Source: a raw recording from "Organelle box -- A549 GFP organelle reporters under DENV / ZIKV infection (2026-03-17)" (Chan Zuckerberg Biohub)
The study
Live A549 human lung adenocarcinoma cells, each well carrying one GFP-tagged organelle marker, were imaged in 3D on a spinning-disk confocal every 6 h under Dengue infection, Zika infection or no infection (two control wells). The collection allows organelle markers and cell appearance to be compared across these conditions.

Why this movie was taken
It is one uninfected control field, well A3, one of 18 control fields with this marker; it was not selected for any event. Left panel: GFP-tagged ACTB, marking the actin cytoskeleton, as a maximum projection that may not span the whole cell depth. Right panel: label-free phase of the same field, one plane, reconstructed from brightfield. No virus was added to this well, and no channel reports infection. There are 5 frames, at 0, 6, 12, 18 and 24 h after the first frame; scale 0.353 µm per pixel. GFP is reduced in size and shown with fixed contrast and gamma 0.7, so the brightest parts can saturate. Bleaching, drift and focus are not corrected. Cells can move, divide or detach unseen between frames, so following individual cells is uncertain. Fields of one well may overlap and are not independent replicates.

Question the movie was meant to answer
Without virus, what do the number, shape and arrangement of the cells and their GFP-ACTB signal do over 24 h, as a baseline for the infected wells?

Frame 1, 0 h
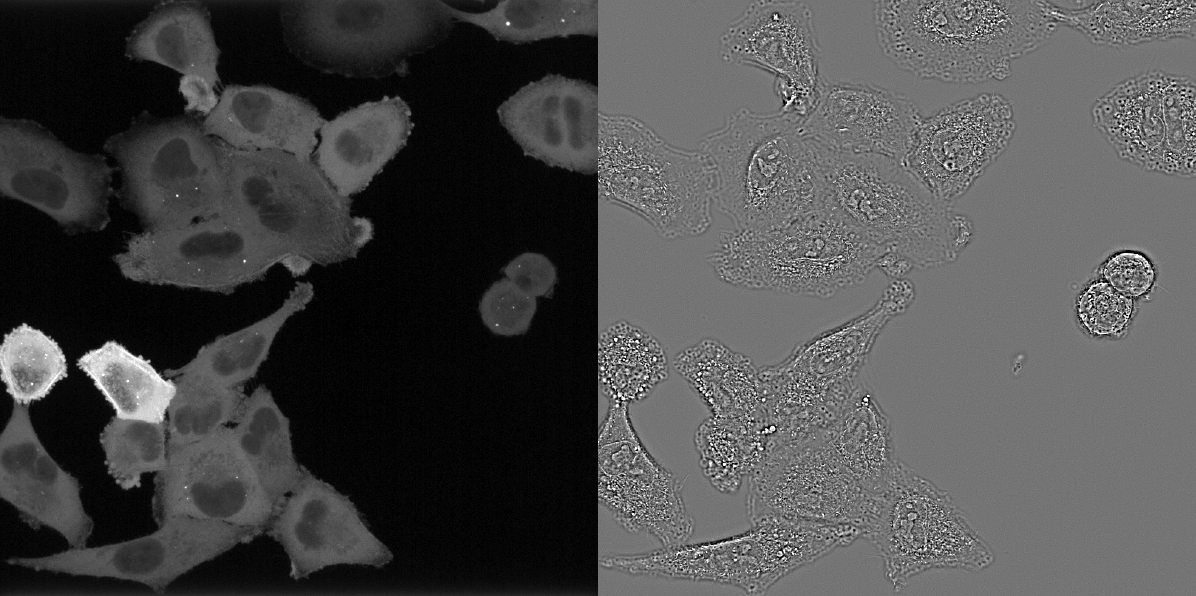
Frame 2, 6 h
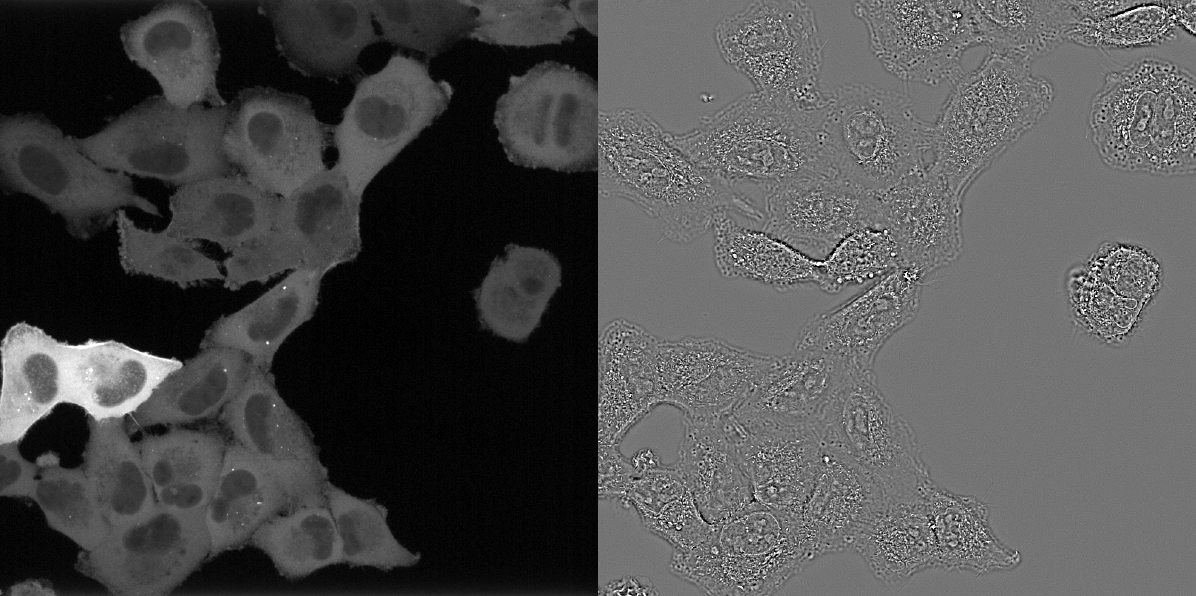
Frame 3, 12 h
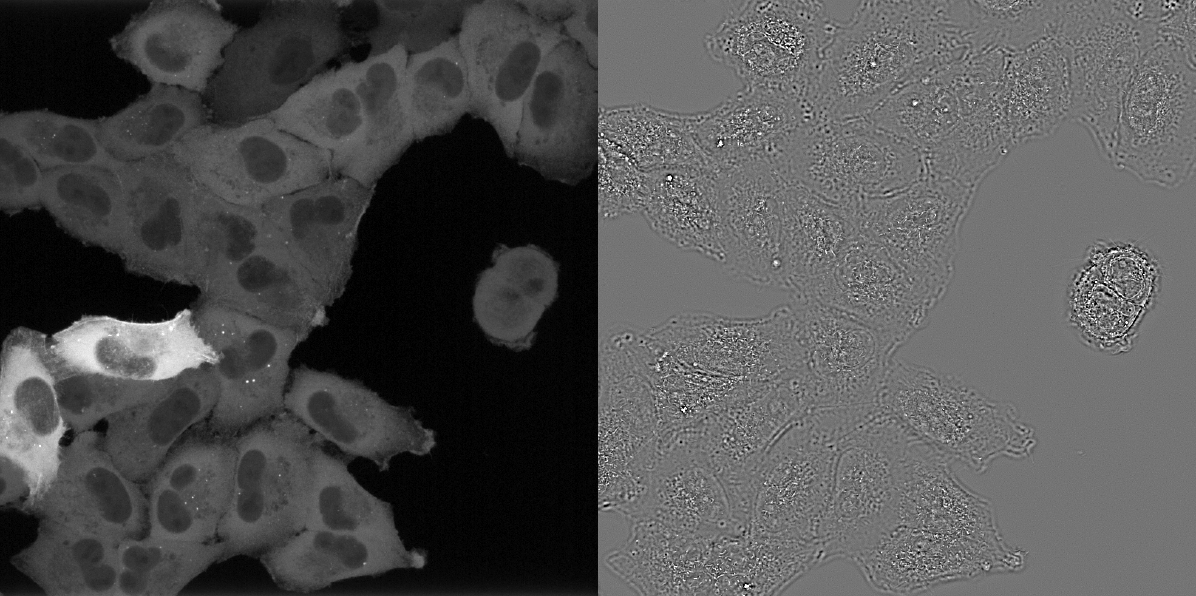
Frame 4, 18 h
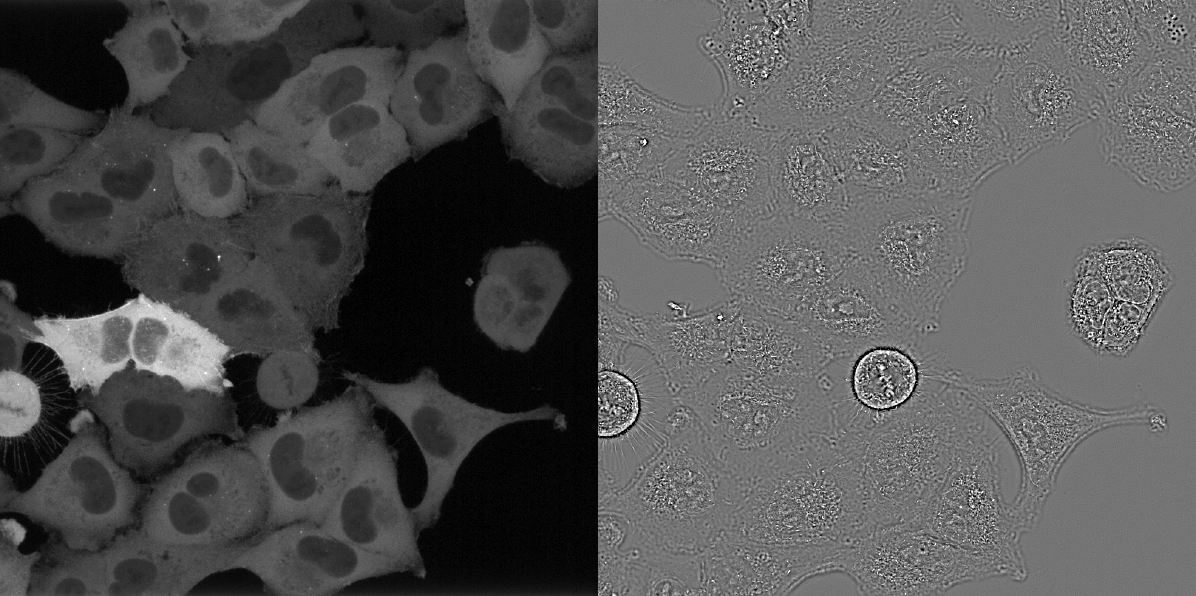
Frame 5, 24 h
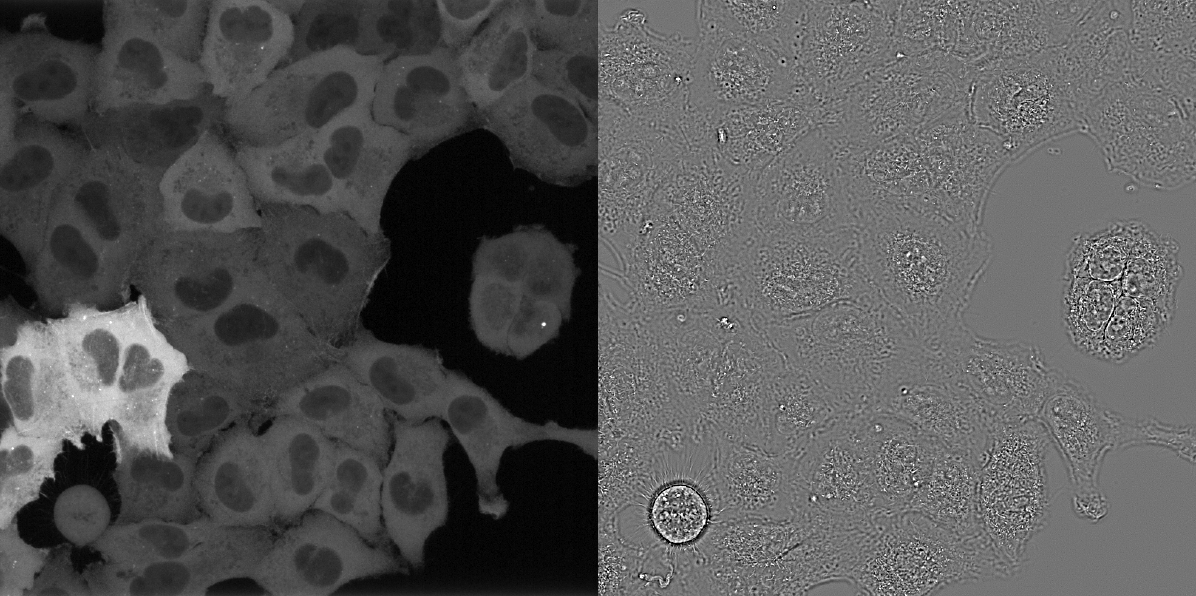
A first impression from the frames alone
Isolated pair grows into a four-compartment compact colony without scattering. Seen: two rounded touching bodies at 0 h become one compact outline with internal borders, with three compartments at 18 h and four at 24 h. The cluster keeps strong phase contrast, which suggests it stays thick, although bare substrate surrounds it. Sheet cells in the same field flatten and some extend processes. Inference: this is a small clone with stable strong cell-cell adhesion or weak substrate adhesion, so two spreading phenotypes coexist in one uninfected well. Such a cluster could be mistaken for a rounding or fusion effect in infected wells.

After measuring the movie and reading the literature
Two round cells become a tight four-cell colony
In one uninfected field, a single isolated pair of rounded lung cancer cells became a tight group of four within 24 hours, probably because each cell divided once, and the group stayed less than half as spread per cell as the average cell in the nearby sheet.

What is missing comes first. This is one cluster in one field, no mitosis was caught, and the tests that would give a cause (cell height, adhesion markers, later frames, inheritance) cannot be run on these files.

What is seen is clear. Two round, touching cells sit alone on bare surface at 0 h. The object has two bordered compartments at 6 and 12 h, three at 18 h and four at 24 h. It is separate from the sheet in 5 of 5 frames and moves only 1-2 µm net. The borders appear in unprojected phase as well as GFP, so projection did not create them.

One in-place division per founder is the simplest account. Continuous isolation argues against recruits. Borders and lasting GFP steps argue against fusion: at 24 h the lower two cells read 0.173 and 0.167, the upper two 0.117 and 0.124, following the 12 h founders at 0.172 and 0.143. Against a strong lineage reading, the founders were equal at 0 h (0.129 each), and cell height may affect these values.

The cluster is poorly spread: about 250-400 µm2 per cell, against a sheet mean of about 820-830 µm2. Threshold choice changes its area by at most 10%. Its phase contrast exceeds 92-98% of sheet pixels. Ordinary mitotic rounding usually ends sooner: all 4 round mitotic bodies followed in uninfected fields were replaced by flat cells 6 h later, and 2 of 3 in the Zika field. A contrast score supported this only weakly in one control field and failed in the Zika field.

'Without scattering' holds for 24 h in this one case. 'Stable' does not: area rose 60% from 0 to 12 h without division and contrast fell about 25%. Slow or late spreading therefore remains likely, and strong cell-cell adhesion, weak substrate adhesion and a heritable clone are all untested.

None of 5 other movies shows an isolated compact cluster for 24 h, but they held only two isolated objects, so this says little about frequency. The claim that such a cluster could be mistaken for an infection effect was not tested.

The record has no paper, and one search found none. The nearest paper opened, PMC11493642, already describes round packed holoclone colonies and loose migratory paraclones in A549; PMC11855057 describes compact holoclones in drug-selected A549. What is left is a short time course of one small colony that fits known A549 variation: a useful baseline note, not a new phenotype. The z-stacks and a count over all 18 control fields would settle height and frequency.

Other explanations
1. One multinucleate or fused body. Against: phase borders between all compartments, and GFP steps kept between compartments from 6 to 24 h. About 0.03.
2. Extra cells joined by migration. Against: isolated in 5 of 5 frames, GFP matches the earlier cells. The 6 h gaps leave it open. About 0.04.
3. Late attachment or delayed spreading, a transient state. For: round at 0 h, area up 60% from 0 to 12 h without division, contrast down 25%. Against: still about 336 µm2 per cell at 24 h. Likely contributor; not separable from 4 in 24 h.
4. Stable, inherited holoclone-like state (the first reader's 'clone'). For: compact, immobile, daughters compact for the 0-12 h they are seen. Against: n = 1, one division per founder, area rising and contrast falling, no adhesion marker. About 0.2.
5. Ordinary mitotic or post-mitotic rounding. Tested: of 7 round mitotic or just-divided bodies (2 main, 2 control B3, 3 ZIKV) all 4 in uninfected fields were replaced by flat cells one frame later; of the 3 in the ZIKV field 2 were, and 1 left a cell with a still rounded edge. The contrast score agreed in the 2 main cases (62.8 to 22.1, 57.1 to 30.4), weakly in B3 (58.7 to 38.8, 56.0 to 41.6), and failed in ZIKV (51-70 afterwards), where textured neighbours dominate it. So rounding alone is unlikely to last 24 h, but it may explain the 0 h frame.
6. Focus, projection or display. The two-, three- and four-part borders appear in phase, which is not projected, as well as GFP, so projection did not make them. Projection could alter the GFP levels and nuclear darkness, and the single phase plane could exaggerate contrast in tall cells. Nuclei darken less in the cluster (0.63-0.93 at 18-24 h, hand-placed) than in the sheet (median 0.55, segmented), consistent with height but measured two ways.

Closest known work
Nearest: PMC11493642 (passages read). It states that parental A549 contains holoclones, which form 'round packed colonies' with an epithelial phenotype, and loosely packed, migratory, mesenchymal-like paraclones. Same: cell line, compact round colony, more spread cells beside it. Differs: established subclones, not one cluster over 24 h. What is left as new: only a time course from two to four cells in one GFP-ACTB control field.
PMC11855057 (passages read): holoclone, meroclone and paraclone lines from cisplatin-resistant A549; holoclones form tight compact colonies. Differs: drug-selected.
PMC6883680 (passages read): says the authors earlier described holo-, mero- and paraclonal cells in parental A549. Differs: mitochondrial mass and drug response.
PMC8056724 (not opened, abstract opening only): A549 paraclone fraction rises after chemotherapy.
PMC9399860 (not opened, abstract opening only): A549 spreading and fibronectin density; relevant to the attachment rival.

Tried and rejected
Automatic nuclear segmentation failed inside the cluster (fragments of 33-69 µm2, none at 0 h), so compartments were counted by eye. In the sheet it gave 20 and 37 with misses and false hits, so cells were recounted by eye as 20 and 41; this replaces an earlier rougher estimate.
The high-contrast patch detector also flags round mitotic and many textured cells, more in the two infected movies, so it is not specific. As a re-spreading score it failed in the ZIKV field.
The isolated-object search is limited by edge-touching cells and by the foreground reaching 99-100% in some late frames.
The rising GFP sum was not used as mass, because the panel is a maximum projection.
Not tested: whether the cluster would be mistaken for an infection effect; the other 15 or so control fields.

